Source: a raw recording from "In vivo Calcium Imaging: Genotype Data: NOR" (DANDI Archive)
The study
Male mice of an HIV-1 Tat transgenic line, a model of how this viral protein affects the brain, were imaged with a head-mounted one-photon nVista miniscope. Tat(+) mice and Tat(-) controls are compared without any drug treatment, in sessions labelled novel object recognition.

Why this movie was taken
It is one recording of the collection, from a Tat(-) control (Animal#3, 103 days old), about 5 min into its session. The excerpt was not chosen for its content and may be uneventful. Left: fluorescence at fixed contrast. Right: the same field as dF/F with diffuse background removed, from each pixel's 35th percentile in the clip (black) to +1.5% (white), a narrow range that also makes noise visible. A neuron shows there as a bright spot when its calcium rises; vessel and lens edges can flicker with movement. The clip has 200 frames over 0-59.64 s, about 0.3 s apart, each averaging 3 raw frames (about 10 Hz), binned 3x3 and rigidly motion-corrected; bleaching is not corrected. Brain region, indicator, spatial scale and object-contact times are not given; the picture may be rotated or mirrored.

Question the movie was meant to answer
During this minute, does calcium change in individual cells of this control mouse, and if so where, when and for how long?

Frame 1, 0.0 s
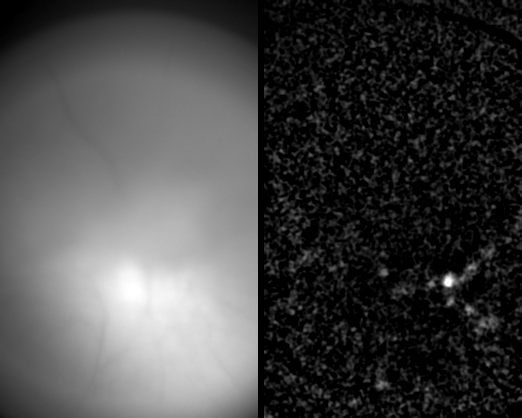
The living tissue here is a patch of brain in an awake, untreated Tat(-) control mouse, where neurons, their processes and the vessels supplying them sit beneath a miniature microscope. When a neuron fires, voltage-gated channels let calcium in; the indicator brightens within a fraction of a second, then fades over roughly a second or more as pumps and exchangers clear the ion and the indicator releases it. Brightness therefore reports recent spiking, smoothed in time. Tat can disturb neuronal calcium and excitability, so this animal supplies the baseline for asking which cells become active, and for how long.

Indicator fluorescence is uneven: it is strongest in one broad zone, probably where labelled cells and neuropil are dense or near focus, while blood absorbs light and leaves vessels as thin dark lines. Within the zone's flank, one compact, soma-like spot already exceeds its own low baseline, so a single neuron has probably been caught with raised calcium. Faint beaded arms radiate from it. They could be its dendrites or neighbouring cells and processes active together, but tissue movement along vessel edges could also produce them. Most of the field shows only noise-level signal, meaning few cells are detectably active, not that the rest are silent. The onset of this rise was missed; its decay will test the neuronal reading.

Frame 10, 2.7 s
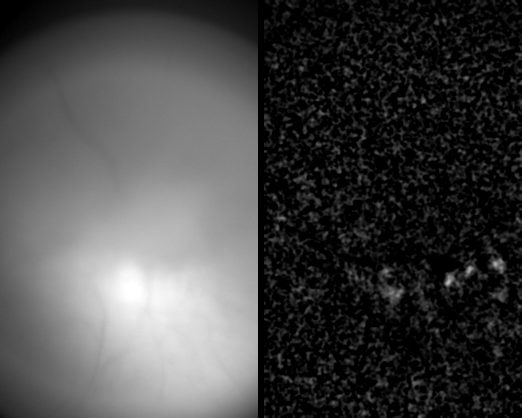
One neuron probably clears its calcium after a burst. The spot is still strong at 0.6 s, about 60% of its peak at 0.9 s and barely a third at 1.2 s. This smooth decay in one place is what pumping out calcium and unbinding of the indicator should produce. Its surroundings keep different time. As the spot fades, a streak beside it strengthens, then gives way to a more distant patch by 2.4 s. A compact bead at the far end of one arm also peaks then, and at 2.7 s the spot partly returns at the same place, in a more elongated form.

Dendrites filled by one cell's spikes should broadly rise and fall with their soma, so the arms now look less like its dendrites and more like several cells or processes taking turns. The signals lie along the steep border of the brightest tissue, where movement would matter most, yet the tissue stays put sideways to within a few percent of the spot's width, far too little to produce such a rise. Focus, blood content or out-of-focus cells may still shape the diffuse parts. A repeat of the compact shape would strengthen the single-neuron reading.

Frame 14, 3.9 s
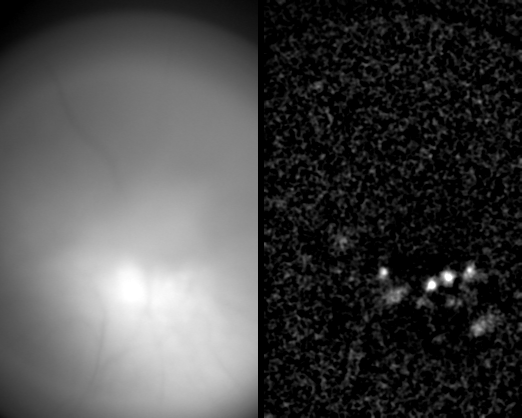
Several neurons along the edge of the brightest tissue probably raise calcium here, close together in time but not in lockstep. The spot that partly returned at 2.7 s rounds up, is strong by 3.6 s and still bright at 3.9 s. Its centre settles about a third of a spot's width from where it was at 0.0 s, so a closely overlapping neighbour may be taking over from the first cell. A second compact spot, farther along the border, builds from 3.0 s, peaks near 3.6 s and is already weaker at 3.9 s. A third, beside the first, is faint at 3.3 s, present at 3.6 s and among the brightest at 3.9 s, while a fourth on the first spot's other side, faintly active throughout, also peaks then. Another, nearer the dim lower tissue, is seen only at 3.3-3.6 s.

Fixed places with separate rise times fit spiking cells better than one brain shift, which should alter the border together. The broad patches that also brighten could be out-of-focus cells or neuropil. Repeated, independent transients at these places would strengthen the neuronal reading.

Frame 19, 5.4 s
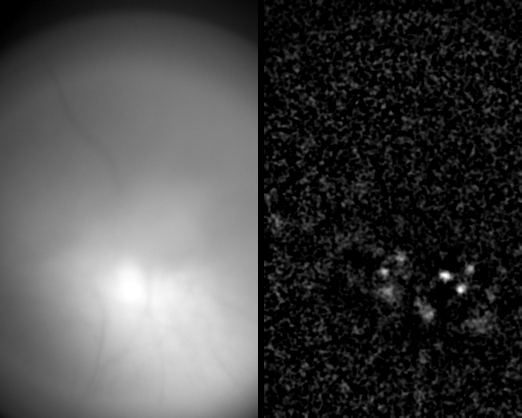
Calcium appears to rise and fall in adjacent neurons on different schedules, the clearest sign so far of individual cells here. The spot that joined beside the original one fades at a fixed place from 3.9 s and is gone by 4.8 s, a time course that fits clearance after a brief burst. The original strengthens meanwhile, peaks around 4.5-4.8 s and is clearly dimmer by 5.4 s. Active since 2.7 s, this site probably reflects repeated spiking, or two overlapping cells, rather than one burst. On its opposite side, a new compact spot emerges at 4.5 s, is strong by 4.8 s and persists.

Across a thin vessel, an isolated spot dips by 4.2-4.5 s, jumps back at 4.8 s and then dims stepwise through 5.4 s, so it probably fires again. Loss on one flank of the original and gain on the other would need a tissue shift of about two spot widths, which the steady vessels rule out. Diffuse patches remain unresolved: out-of-focus cells or neuropil.

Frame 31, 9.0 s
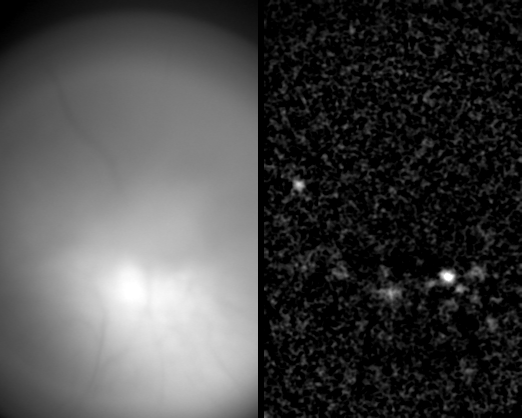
Neurons along the bright border now appear to clear their calcium and then fire again, which is the repeat I was waiting for. The two neighbouring compact spots, one nearer the brightest tissue and one farther out, fade from 5.4 s, the inner more smoothly, and the inner is nearly lost by 7.2 s. They then separate. The outer returns first and alone at 7.5 s, while the inner only partly recovers at 7.8 s. The outer nearly disappears at 8.1 s, flares again at 8.4 s and fades as the inner flares strongly by 9.0 s. Two outer rises less than a second apart, then a switch to the inner, suggest separate spike trains in two cells. The inner spot returns rounder and very slightly displaced, so a closely overlapping neuron remains possible.

Far from this border, an isolated spot appears by 9.0 s in dimmer, smooth tissue with no vessel edge beside it. Movement explains this poorly, so a neuron's sudden calcium rise is likely, pending its decay. The broad patches still change shape and remain unresolved.

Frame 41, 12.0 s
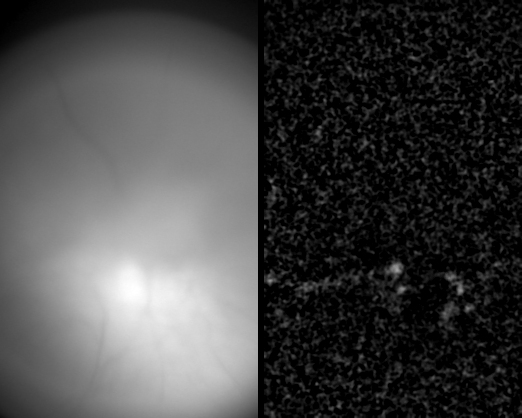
Three neurons probably finish calcium transients of quite different lengths here. The inner border cell stays strong through 9.6-10.5 s, probably from sustained spiking, then clears smoothly: dimmer by 11.1 s, about two-thirds of its peak at 11.4 s, less than half at 11.7 s and barely distinct at 12.0 s. The isolated cell in smooth tissue has dropped sharply by 9.3 s and is almost gone by 9.6 s, so its rise was a short one, as after one or a few spikes.

Over the brightest tissue, a diffuse patch flares by 9.6 s, and a compact spot stands out on its edge by 9.9 s. The spot stays fixed and outlasts most of the patch, fading by 12.0 s, which suggests one focused cell beside out-of-focus cells or neuropil. Farther along the border, another spot is brief, rising at 10.8 s, bright at 11.1 s and weaker by 11.4 s.

Faint streaks at 10.5-11.1 s coincide with a faint arc at the lens rim, so movement probably explains them. A second small spot in the dim tissue at 10.8-11.4 s overlaps them in time and stays uncertain, as does the similar line at 12.0 s.

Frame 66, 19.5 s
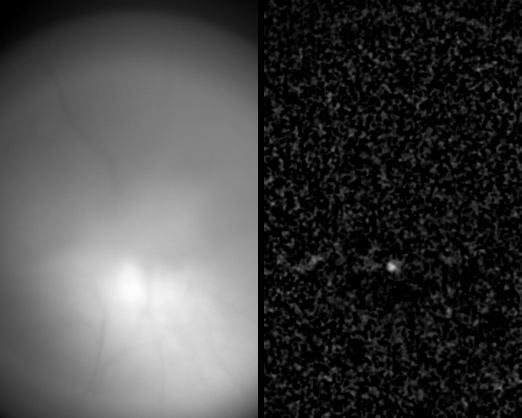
Two neurons now hand over as the brightest calcium sources, and the first probably fires at least twice. Before that, at 12.3-12.6 s, three other spots rise briefly together around the border, near the last bright sites. The compact spot on the bright zone's flank, probably the inner border cell, flares by 12.9-13.2 s, weakens by 14.4 s, flares again at 15.6 s, dims by 17.1 s and is lost by 18.3 s. It returns at the same place while the tissue around it changes shape, so two bursts, each followed by calcium clearance, explain it well. A close neighbour flares at 16.2 s as it declines.

A second cell, at the edge of the brightest tissue, appears abruptly at 17.7 s, peaks at 18.0 s and is already dimmer at 19.5 s. It sits very close to a spot seen at 12.0-12.3 s, but slightly offset, so this is either renewed firing or an overlapping neighbour.

Far away in smooth, dim tissue, a spot rises by 15.0 s, peaks at 15.3 s and fades through 15.9 s, a transient of about a second that movement explains poorly. Diffuse patches still come and go, and the dark area beside the second cell may reflect background removal or blood.

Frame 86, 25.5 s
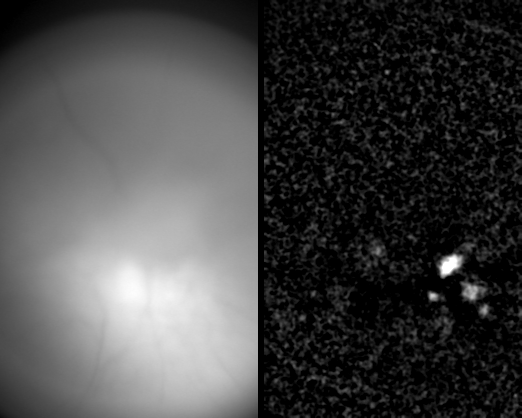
Several border neurons probably raise calcium together by 25.5 s, the largest joint rise since about 4 s, after more separate activity. The cell that flared at 18 s keeps its place and fades slowly, still faint at 24.6 s and gone by 25.5 s. That tail is long for one brief burst, so some continued spiking is likely.

Beside the brightest tissue, a compact cell flares at 22.2-22.5 s, dims by 23.4 s, nearly disappears by 24.6 s and brightens again at the same place by 25.2-25.5 s, strong support for a neuron. On the far flank, a spot stands out briefly at 23.1-23.7 s. A border cell then becomes the main source, rising at 23.7 s, peaking at 24.0 s and flaring again more weakly at 24.9 s. Another spot, faint at 20.4-21.6 s, also returns in place at 25.5 s.

The brightest source at 25.5 s is elongated and lies about a spot's width from that border cell. Both contribute at 25.2 s, so it is probably a neighbouring cell or two overlapping ones. The tissue holds its position as they rise, so shared input is a possible cause. The dark areas between them may come from background removal beside bright cells. Their decay will help decide.

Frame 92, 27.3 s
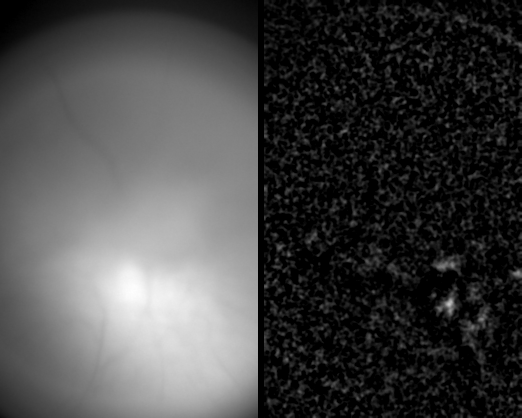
The border neurons probably stop bursting together and clear their calcium, the decay I wanted to see. The brightest, elongated source stays in place and fades progressively from 25.8 s, to a weak patch by 27.0 s. The cell across from it, which peaks at 25.8 s, declines over the same period, while the smaller spot farther out is lost sooner and the small inner one lingers faintly until about 26.7 s. Smooth fading at fixed positions over 1-2 s fits calcium clearance and indicator unbinding better than tissue snapping back, so a shared burst of input is plausible, though overlapping cells remain possible. The lens-rim arc persists as the spots fade, so it does not track them. The dark surrounds may partly come from background subtraction beside bright cells.

At 27.3 s a spot appears abruptly between the fading cells. It lies where a brief spot stood at 12.3-12.6 s, so the same neuron has probably started to fire again. Displacement explains a return to the same place poorly.

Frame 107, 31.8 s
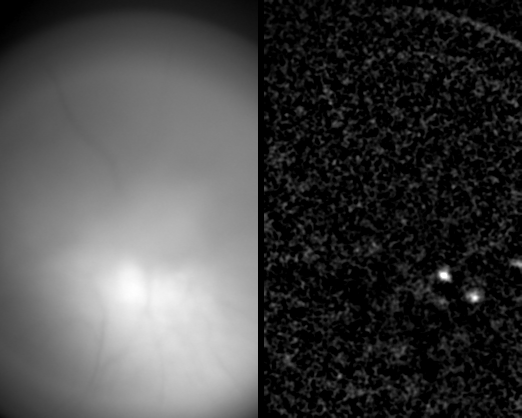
Two border neurons probably fire nearly together at the end of this interval, repeating an earlier pairing. The brighter site, on the upper border, is active at 28.2 s and dims to a broader patch by 29.4 s, then brightens again at 29.7 s, when the second site also becomes bright. Both fade by 30.3-30.6 s. As they do, a flare at 30.3 s appears just beside the second, at the place where the outer of two neighbours alternated at 5-9 s, so that cell is probably firing again.

At 31.2 s the paired sites are only modestly bright. The upper one is compact and strong at 31.5 s and the second follows at 31.8 s. A rise within 0.3-0.6 s fits calcium entering during a spike burst, and the small lag suggests two cells.

The spot that appeared at 27.3 s is weak by 28.2 s and lost by 28.8 s, consistent with a brief transient. Farther out, another compact spot is bright at 28.5 s and gone by 29.4 s.

Shared input could explain the paired rises, though two instances cannot show it. The lens-rim arc was present before them and the tissue holds its position, so movement is unlikely to be the cause.

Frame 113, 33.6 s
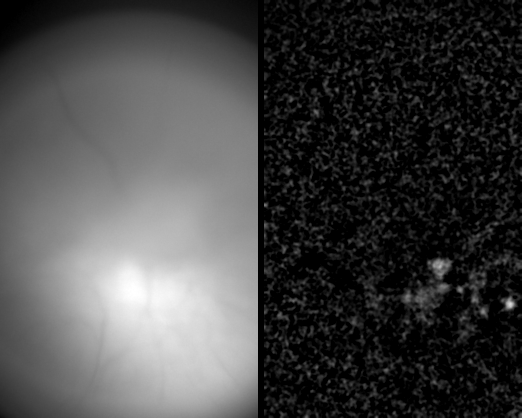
The paired border neurons probably stop firing and clear their calcium, while a third cell between them becomes active. The upper one weakens first, to about 70% of its 31.8 s level by 32.1 s and 40% by 32.4 s, a pace much like the first decay at 0.6-1.2 s. The second fades in place, dim by 32.4 s and faint through 33.0 s. Such different tails argue against a single shift and fit two cells that stopped spiking at different moments. The cell between them emerges at 32.4 s, is strongest at 32.7-33.0 s, dims by 33.3 s and is nearly lost at 33.6 s, a complete short transient. It stands where the flare at 30.3 s stood, so it has probably fired twice in three seconds.

The diffuse patch beside them builds from 32.1 s and persists, changing shape; slow out-of-focus or neuropil activity could do this.

At 33.6 s, a broad rounded source appears beside the former upper site, and a compact one flares farther out, at a place silent until now. These may be further neurons, but the lens-rim arc weakens sharply and faint streaks appear in that same frame, so their decay must decide.

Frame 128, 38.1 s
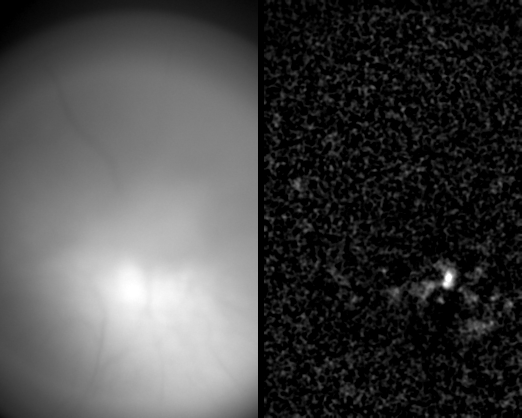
Two neurons flagged as doubtful at 33.6 s now behave like genuine calcium sources. The upper border cell sharpens, stays strong at 34.2-35.1 s, then dims in place through 36.0 and 36.6 s to a trace at 37.2 s. This rise and slow fade of several seconds suggest sustained spiking followed by clearance. The outer cell peaks at 33.9 s, is absent at 35.1-36.0 s, intense again at the same spot by 36.6-36.9 s and weak by 38.1 s, so it probably fires twice. The lens-rim arc is faint at its first peak and stronger at 36.0 s, while the cell is dark, so this sign of movement does not track it.

As the upper cell fades, two neighbours light up: one, close to the site last active at 33 s, emerges at 36.6 s and brightens, and a second joins by 36.9 s. At 38.1 s, an elongated source overlaps the second cell's site and extends toward the upper cell, while the first is lost. The tissue moves far too little for this, so an overlapping neighbour is probably joining in.

Far away in smooth dim tissue, a spot appears briefly at 37.8 s, on or beside the site that flashed at 9.0 s, and is already weak at 38.1 s. An isolated neuron has probably fired again.

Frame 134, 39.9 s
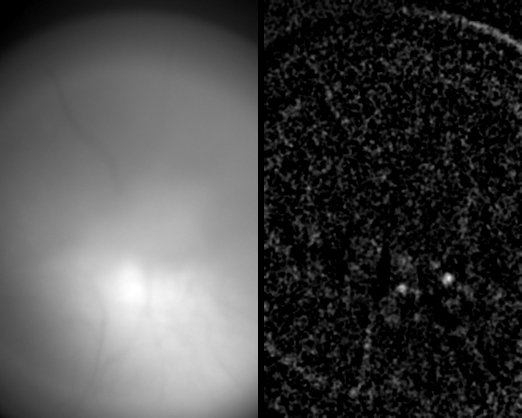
Two border neurons probably complete staggered calcium rises and begin clearing. The elongated source flagged at 38.1 s rounds into one compact, intense spot by 38.4–38.7 s, then dims in place through 39.9 s. That slow fade of about a second favours continued firing in one cell over displaced tissue, although an overlapping neighbour may have contributed to its first, elongated shape.

As it passes its peak, a second cell nearer the brightest tissue becomes active. Only a diffuse, shape-changing patch marks its site at 38.4–38.7 s; by 39.0 s a sharp spot stands there, still strong at 39.3 s and weak by 39.9 s. A rise within about 0.3 s and a slower decay fit a brief spike burst. A fainter spot between the two is lost by about 39.3 s.

The lens-rim arc and beaded lines along vessels strengthen at 39.6–39.9 s, so the tissue probably shifts then. This may hasten the apparent dimming, but both rises came before it.

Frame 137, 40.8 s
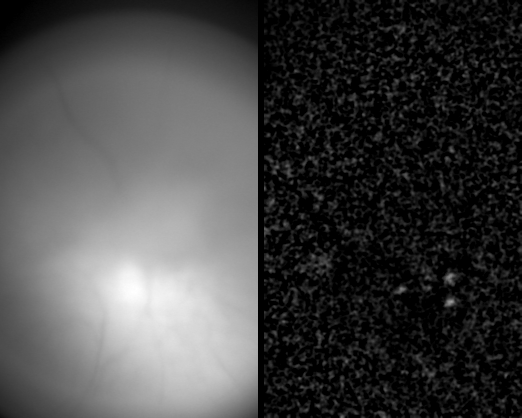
A third border neuron probably fires while its two active neighbours go on clearing calcium. Its site, close beside the brighter cell, is dark at 39.9 s but holds a compact, moderately strong source by 40.2 s. It stays so at 40.5 s and is dimmer at 40.8 s. A rise within about 0.3 s with fading about half a second later fits a brief spike burst, though the decay is not complete. The same place lit up briefly at 12.3-12.6 s and again at 27.3-27.6 s, so one cell has probably fired on three occasions. Meanwhile the brighter cell weakens steadily in place to a blurred remnant, and the inner one fades at much the same pace to a faint spot, its tail now exceeding a second.

The lens-rim arc, with the vessel lines at 39.9 s, suggested a tissue shift. The lines are largely gone by 40.5 s and the arc by 40.8 s, yet all three spots remain at their sites. Displacement alone therefore explains them poorly. A diffuse patch across the bright zone, faint at 40.5-40.8 s, remains unresolved.

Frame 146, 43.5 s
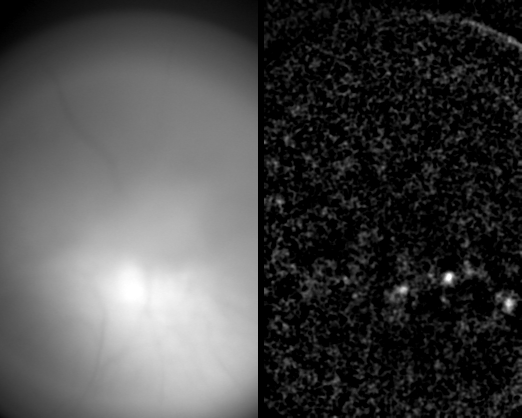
The border neuron that had dwindled to a blurred remnant probably starts firing again while its neighbours finish clearing calcium. Its spot brightens modestly at 41.4 s, then climbs from 42.0 s to an intense, compact source at 42.6-43.2 s and stays strong at 43.5 s. This slower build-up suggests that continued spikes add calcium faster than the cell clears it. The third cell, which rose at 40.2 s, is weak by 41.4 s and almost lost by 41.7 s, completing a short transient.

The inner cell fades out by 42.0 s, then returns near its site by 43.2 s within a diffuse patch, probably renewed firing with out-of-focus signal around it. The lens-rim arc reappears at 42.0-42.6 s but is much weaker at 43.2 s while both cells shine, so movement does not account for them.

Far away in dim tissue, a spot bright at 43.2 s is only a trace by 43.5 s, perhaps a very brief transient. At 43.5 s the outer cell lights up at exactly the place where it peaked at 33.9 and 36.9 s, after some five seconds of silence. The arc returns in the same frame, but a third rise at one fixed place is better explained by renewed firing.

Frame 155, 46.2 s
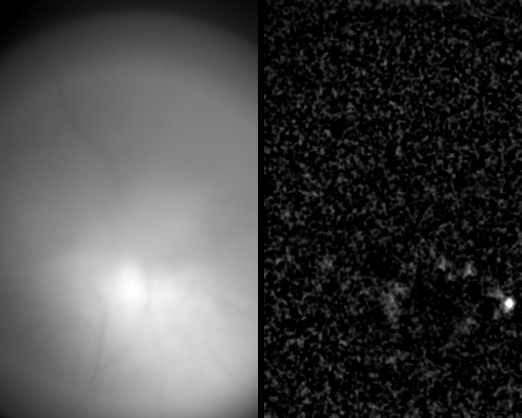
The outer neuron fires twice more, which makes it the most regularly recurring source so far. It brightens to 43.8 s, falls by 44.4 s and leaves only a faint, irregular patch through 45.0-45.6 s, then returns compact and intense at the same place by 46.2 s, probably its fourth burst since 33.6 s. The lens-rim arc accompanied the rise at 43.5 s but is weak at 46.2 s, so movement alone explains it poorly. Calcium clearance followed by a fresh spike burst fits better.

The intense border neuron meanwhile probably stops firing, because its spot dims in place from 43.8 s to a trace by 45.0-45.3 s. The faint spot near it from 45.6 s is offset, so it may be a neighbour. Another adjacent cell brightens at 43.8 s, is lost at 44.4 s and returns at 45.6 s, clearest at 45.9 s and weaker again at 46.2 s, probably repeated weak firing.

The inner cell sharpens at 43.8 s, then blurs into a streak and a changing patch, perhaps with out-of-focus or neuropil signal. The short line over the brightest tissue at 45.0 s comes with a returning rim arc and may reflect slight displacement.

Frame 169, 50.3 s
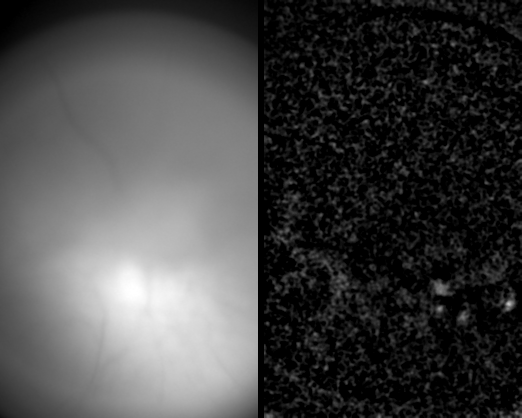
The outer neuron probably bursts again, its fifth rise since 33.6 s, after clearing calcium from the burst at 46.2 s. Its intense spot breaks into a weaker, irregular patch by 46.8 s and is only a faint blur through 48.3-48.9 s. It returns at the same place from 49.5 s, is compact and strong at 49.7 s, and dimmer by 50.3 s. The lingering blur may come from an out-of-focus neighbour or neuropil.

Between these bursts the inner neuron probably fires: a faint patch at 47.7 s sharpens into a compact source by 48.3 s, dims by 48.9 s and is lost by 50.3 s, a complete transient of about two seconds. A border cell lying between it and the outer neuron, modestly active to 47.7 s, also fades.

By 49.7 s another spot appears between the inner and outer cells, and two more join nearby at 50.3 s. The lens rim has darkened since 48.0 s and diffuse patches spread, so a tissue or focus shift may contribute to these fainter signals. The rim was equally dark at 48.9 s while the outer cell was quiet, so its return is probably real.

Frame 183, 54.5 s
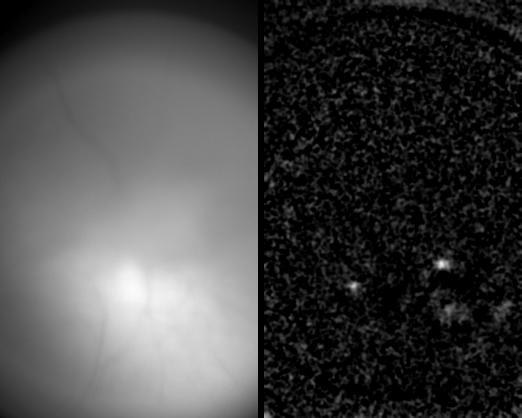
A neuron on the far flank of the brightest tissue, opposite the active border, probably fires two bursts with incomplete calcium clearance between them. It appears by 50.6 s, is compact and intense at 50.9-51.2 s, dims by 51.8 s, lingers faintly through 52.4-53.0 s, then flares at exactly the same place by 53.3-53.9 s and is weaker at 54.5 s. A brief rise at this place at 23.4 s was probably the same cell. The lingering signal suggests slow clearance or sparse continued spiking.

The outer neuron clears its last rise by 51.8 s and bursts once more, its sixth rise, from 52.7 s to a peak at 53.0-53.3 s, leaving only a faint streak by 53.9 s. An upper border cell then rises sharply at 54.2 s and stays bright at 54.5 s. A weaker, broader patch marked its site at 51.8-52.4 s, but it was lost at 53.0-53.9 s.

The lens rim stays dark as these cells alternate, so a common focus shift explains them poorly. Of the spots that joined at 50.3 s, the smallest vanishes by 50.9 s, while diffuse signal near the others remains unresolved.

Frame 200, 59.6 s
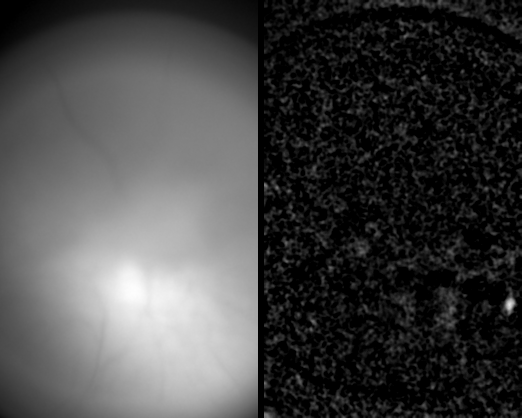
The outer neuron probably fires twice more as the minute closes. It is bright at 55.7-56.0 s, weaker by 56.3 s and lost at 56.9 s, then climbs from a faint signal at 57.8 s to an intense peak at 59.3 s and is already dimmer at 59.6 s. It keeps its place, so these are its seventh and eighth rises since 33.6 s, recently about three seconds apart. A companion spot nearby at 58.4-58.7 s, gone by 59.3 s, stands where faint spots stood at 20.4 and 25.5 s, so it is probably a separate cell.

The upper border cell is nearly lost by 55.4 s, so its burst was brief; its modest return around 58.1 s suggests weaker firing. The far-flank cell clears more slowly, to a trace at 56.3 s. Between these two, a compact spot rises at 56.9 s, peaks at 57.2 s and fades by 57.5-57.8 s. It lies where the isolated spot across the vessel was active at 3-6 s, so that neuron has probably fired again.

Across the minute, individual cells probably do change calcium, mostly along the bright border, for about half a second to three seconds. The final rise's decay is cut off, and the diffuse patches remain unresolved.

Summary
Neurons in this patch of awake mouse brain admit calcium when they spike and clear it afterwards, so indicator brightness gives a smoothed record of recent firing. Over the minute, a small set of compact, soma-like sources, mostly along the border of the brightest tissue, rose and faded on separate schedules. One border cell cleared calcium from 0 to 1.2 s, and at least four were active at 3-4.5 s. Neighbours then alternated at 5-12 s, a flank cell fired twice at 13-18 s, and another border cell flared at 24 s. Several sites rose together at 25.5 s and decayed by 27 s, and pairs rose at 29.7 and 31.5-31.8 s. An outer cell, silent until 33.6 s, then rose eight times at one place, peaking near 33.9, 36.9, 43.8, 46.2, 49.7, 53.0, 55.9 and 59.3 s. The cluster at the border's centre was repeatedly active until about 45 s and mostly quiet afterwards, apart from an upper cell at 54 s. A far-flank cell fired near 23.4, 51 and 54 s. Diffuse patches, probably out-of-focus cells or neuropil, came and went throughout.

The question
Largely answered: calcium probably does change in individual cells, mainly along the bright border, with a few brief events in dim tissue at 9.0, 15.3, 37.8 and 43.2 s. Clear rises last about 0.5-3 s at half height, typically 1.1 s. The best evidence is return to one place after clearance: the outer cell, the far-flank cell, a spot at 3-6 and 57.2 s, and one at 12.5, 27.5 and 40.2 s. The rises also appear in the unprocessed fluorescence. Sideways tissue movement left after correction is only a few percent of a spot's width and could account for at most about 0.2% brightness change, against rises of roughly 1-3%. Focus change and blood remain less well excluded. Sources near the border's centre differ in position by far more than the tissue moves, so they are probably overlapping cells. The movie cannot give exact cell counts, spike numbers or links to object contact.

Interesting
The outer cell stayed dark for 33 s, then fired repeatedly, about 2.4-3.6 s apart over its last six rises. This could mean that a particular stretch of behaviour recruited it, while the central cells fell quiet. I am confident of the recurrence, less of the rhythm and cause. Aligning the whole session's traces to video of the mouse would test it.

Neighbours occasionally rose together (25.5, 31.8 s). Counted over the minute, however, the sites overlapped no more than they would by chance, so largely independent inputs suffice. Confidence is moderate, because background removal beside bright cells can hide shared activity. Source extraction over the whole session, compared with time-shuffled traces, would test it.

Detectable activity clustered along one border. In another control of this collection it also clusters over the brightest zone, while a third shows many cells across its labelled tissue. Labelling and focus may therefore set where cells are seen; out-of-focus fluorescence is a known limit of one-photon imaging (PMC7842953). Confidence is low that the border is a functional group. Histology of indicator expression registered to the field, with imaging at several focal depths, would test it.

